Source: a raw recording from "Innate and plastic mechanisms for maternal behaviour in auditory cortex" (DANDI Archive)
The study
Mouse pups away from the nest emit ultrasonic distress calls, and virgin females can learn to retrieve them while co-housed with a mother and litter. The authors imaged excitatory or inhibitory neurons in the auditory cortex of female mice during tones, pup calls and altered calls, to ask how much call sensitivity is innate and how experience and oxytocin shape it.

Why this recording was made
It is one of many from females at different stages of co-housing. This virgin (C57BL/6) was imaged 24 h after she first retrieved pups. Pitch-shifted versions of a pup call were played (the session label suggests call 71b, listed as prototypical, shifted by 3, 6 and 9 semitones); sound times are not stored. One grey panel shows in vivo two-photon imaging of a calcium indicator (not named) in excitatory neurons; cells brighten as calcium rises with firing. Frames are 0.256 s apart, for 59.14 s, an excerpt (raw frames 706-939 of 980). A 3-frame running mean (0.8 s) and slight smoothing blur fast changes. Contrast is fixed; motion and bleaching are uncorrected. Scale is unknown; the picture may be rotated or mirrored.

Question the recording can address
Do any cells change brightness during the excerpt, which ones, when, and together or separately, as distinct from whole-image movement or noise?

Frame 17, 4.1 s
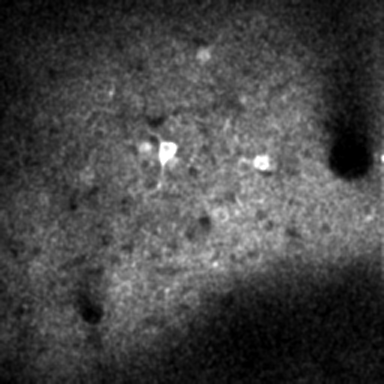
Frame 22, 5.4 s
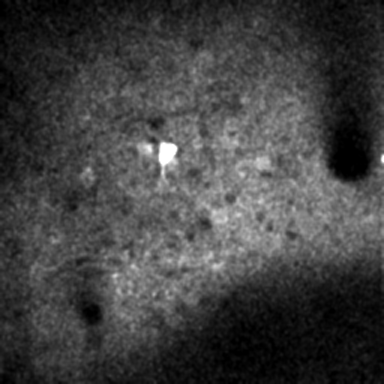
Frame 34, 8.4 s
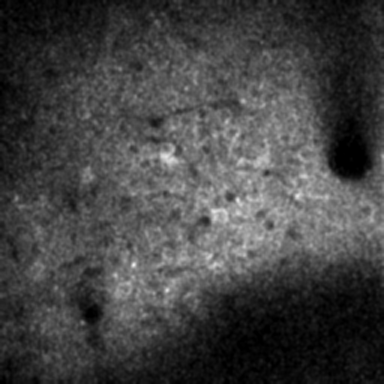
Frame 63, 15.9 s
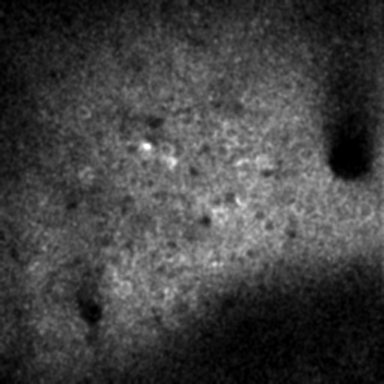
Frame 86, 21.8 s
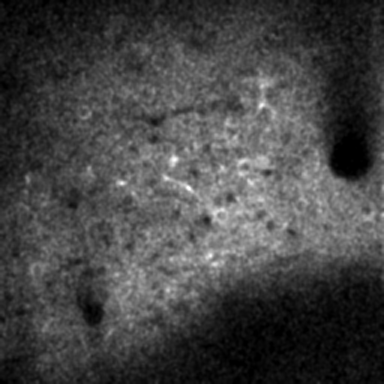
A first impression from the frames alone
Neighbouring neurons share the schedule but trade response strength. Seen: the teardrop neuron is strong near 4, 35 and 45 s, weak near 15 s, and silent near 25 and 55.5 s. The neighbour is strongest near 15 and 25 s and weak near 35 and 45 s. Where one dominates, the other is small. Inference: they may share timing input but prefer different pitches, or inhibition recruited by one may limit the other. Such a division between adjacent cells would show local diversity of call tuning. Six events are few, and clipping hides the peaks.

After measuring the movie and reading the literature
Adjacent neurons share timing, differ in response size
Two adjacent neurons in a mouse's auditory cortex light up on the same roughly 10-second schedule but with different strengths, and six events are too few to show that one gains when the other loses.

What fails first: the proposed trade-off between the two cells is not shown. Over six events the rank correlation of their peaks is -0.49 (two-sided exact p = 0.36), it is weaker in unclipped rim pixels, and it nearly vanishes if trial 3 is removed. On trial 1 both cells are large. Three of 21 pairs of active sites in this movie are as negative. The tests needed to claim pitch preference (sorting by sound) or inhibition (perturbing one cell) cannot be run on this record.

What is seen: in a virgin female 24 h after first retrieval, a small soma brightens on 6 of 6 events about 10.3 s apart, and the teardrop neuron 23 pixels away joins clearly on 3 and weakly on 1, with one clear extra event at 40.2 s. Each can fire fully while the other stays at baseline, so these are two separate cells. That the schedule is sound playback is inferred from its regularity.

Could processing have made it? The 3-frame mean blurs onsets, so sub-second order is unknown. Clipping makes the biggest peaks lower bounds and weakens any amplitude correlation. The excerpt holds 6 events out of the roughly 24 that 980 frames would allow, so a chance run of strong and weak trials is possible. None of these creates two separate somata with separate events. A control patch beside the teardrop rose modestly on trial 5, so the neighbour's smallest peak may include background.

A day later the neighbour is re-found and responds at the same raw frames, with a partly similar profile (Pearson 0.72, one-sided p = 0.056; Spearman 0.60, two-sided p = 0.24). Trial 1 disagrees, a five-trial shift fits equally by rank, the neighbour has an off-schedule rise as well, and sound order on the two days is unknown. This is a lead for stable preference, not proof. The teardrop's soma is out of sight that day, so the pair cannot be retested. Activity elsewhere in the field does not follow the teardrop's trials beyond one cell at the edge; trials 5 and 6 look most alike although the teardrop differs between them.

The best account is shared timing with different preferences plus variability (about 60%), with plain variability the main rival (about 32%). Local diversity of this kind is established for tones in the same strain (PMC7331716; PMC7269667) and for calls between neighbours (PMC5830453). What is left as new is one more pair, with pitch-shifted calls. The source paper could not be opened, so whether it plots such cells is unknown.

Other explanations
1. Independent trial-to-trial variability or adaptation with no fixed preference (about 32%). For: no amplitude test reaches two-sided p < 0.05 with six trials. Against: N's rise and fall partly recur next day.
2. T recruits inhibition onto N, or the reverse (about 5%). For: N is low on trials 4 and 5. Against: both large on trial 1; N's 24 h/48 h ratio is not lower on T-strong trials (12.9, 1.76, 2.63) than on the others (1.65, 1.37, 2.33), though this assumes T was inactive at 48 h, which is unknown: its soma ring is visible at 24 h (91st percentile) and not at 48 h (8th), so it probably left the plane. N dips to 2 when T fires alone at 40 s, but dips as low without T (near 9-10 and 43 s). No perturbation was done.
3. Bleed-through, motion, focus or clipping creates the pattern (about 3%). Against: each cell fires alone; the sign is the same, though weaker, in unclipped pixels. Focus was not measured within events.

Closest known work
Nearest opened: PMC7331716 (passages read), two-photon imaging in awake C57BL/6 and F1 mice: nearby neurons can differ in best frequency and pairwise signal correlations are widely spread, biased positive. Same: neighbours with different preference, same strain. Differs: tones and populations. Left as new: only one further pair, with pitch-shifted pup calls, after first retrieval.
PMC7269667 (passages read): local variability of frequency preference in mouse and ferret. Differs: tones, no calls.
PMC5830453 (passages read): tagged neurons and immediate neighbours in mouse auditory cortex differ in responses to natural calls. Differs: patch recording, not simultaneous pairs.
PMC11538960 (passages read): pairwise correlation depends on distance in developing mouse auditory cortex. Differs: juveniles.
PMC7604497 (abstract only): feature-specific suppression between excitatory cells in visual cortex; a model of perturbation experiments.

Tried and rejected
First registration script failed and was rerun. The 48 h pair test failed because T is not visible. Automatic onset counts in six movies gave no clear population period. Folding on the frame schedule: main 4 sites with at least 3 hits (shifted offsets at most 2, but some sites lie on T's own processes); 48 h 1 (max 1); NV37 0 (max 1); NV32 7 (max 4). Schedule locking was not folded in the baseline or EV23 movies. My first reading of the map correlations as a wider T-like group was withdrawn after masking T's processes and one edge cell. Pair survey after removing two sites on T's processes: 3 of 21 pairs are at or below -0.48, T-N included (6 of 36 before), so T-N is not unusual. The nearest schedule-locked pair in NV32 (10 px, possibly one cell) is positive, 0.77.

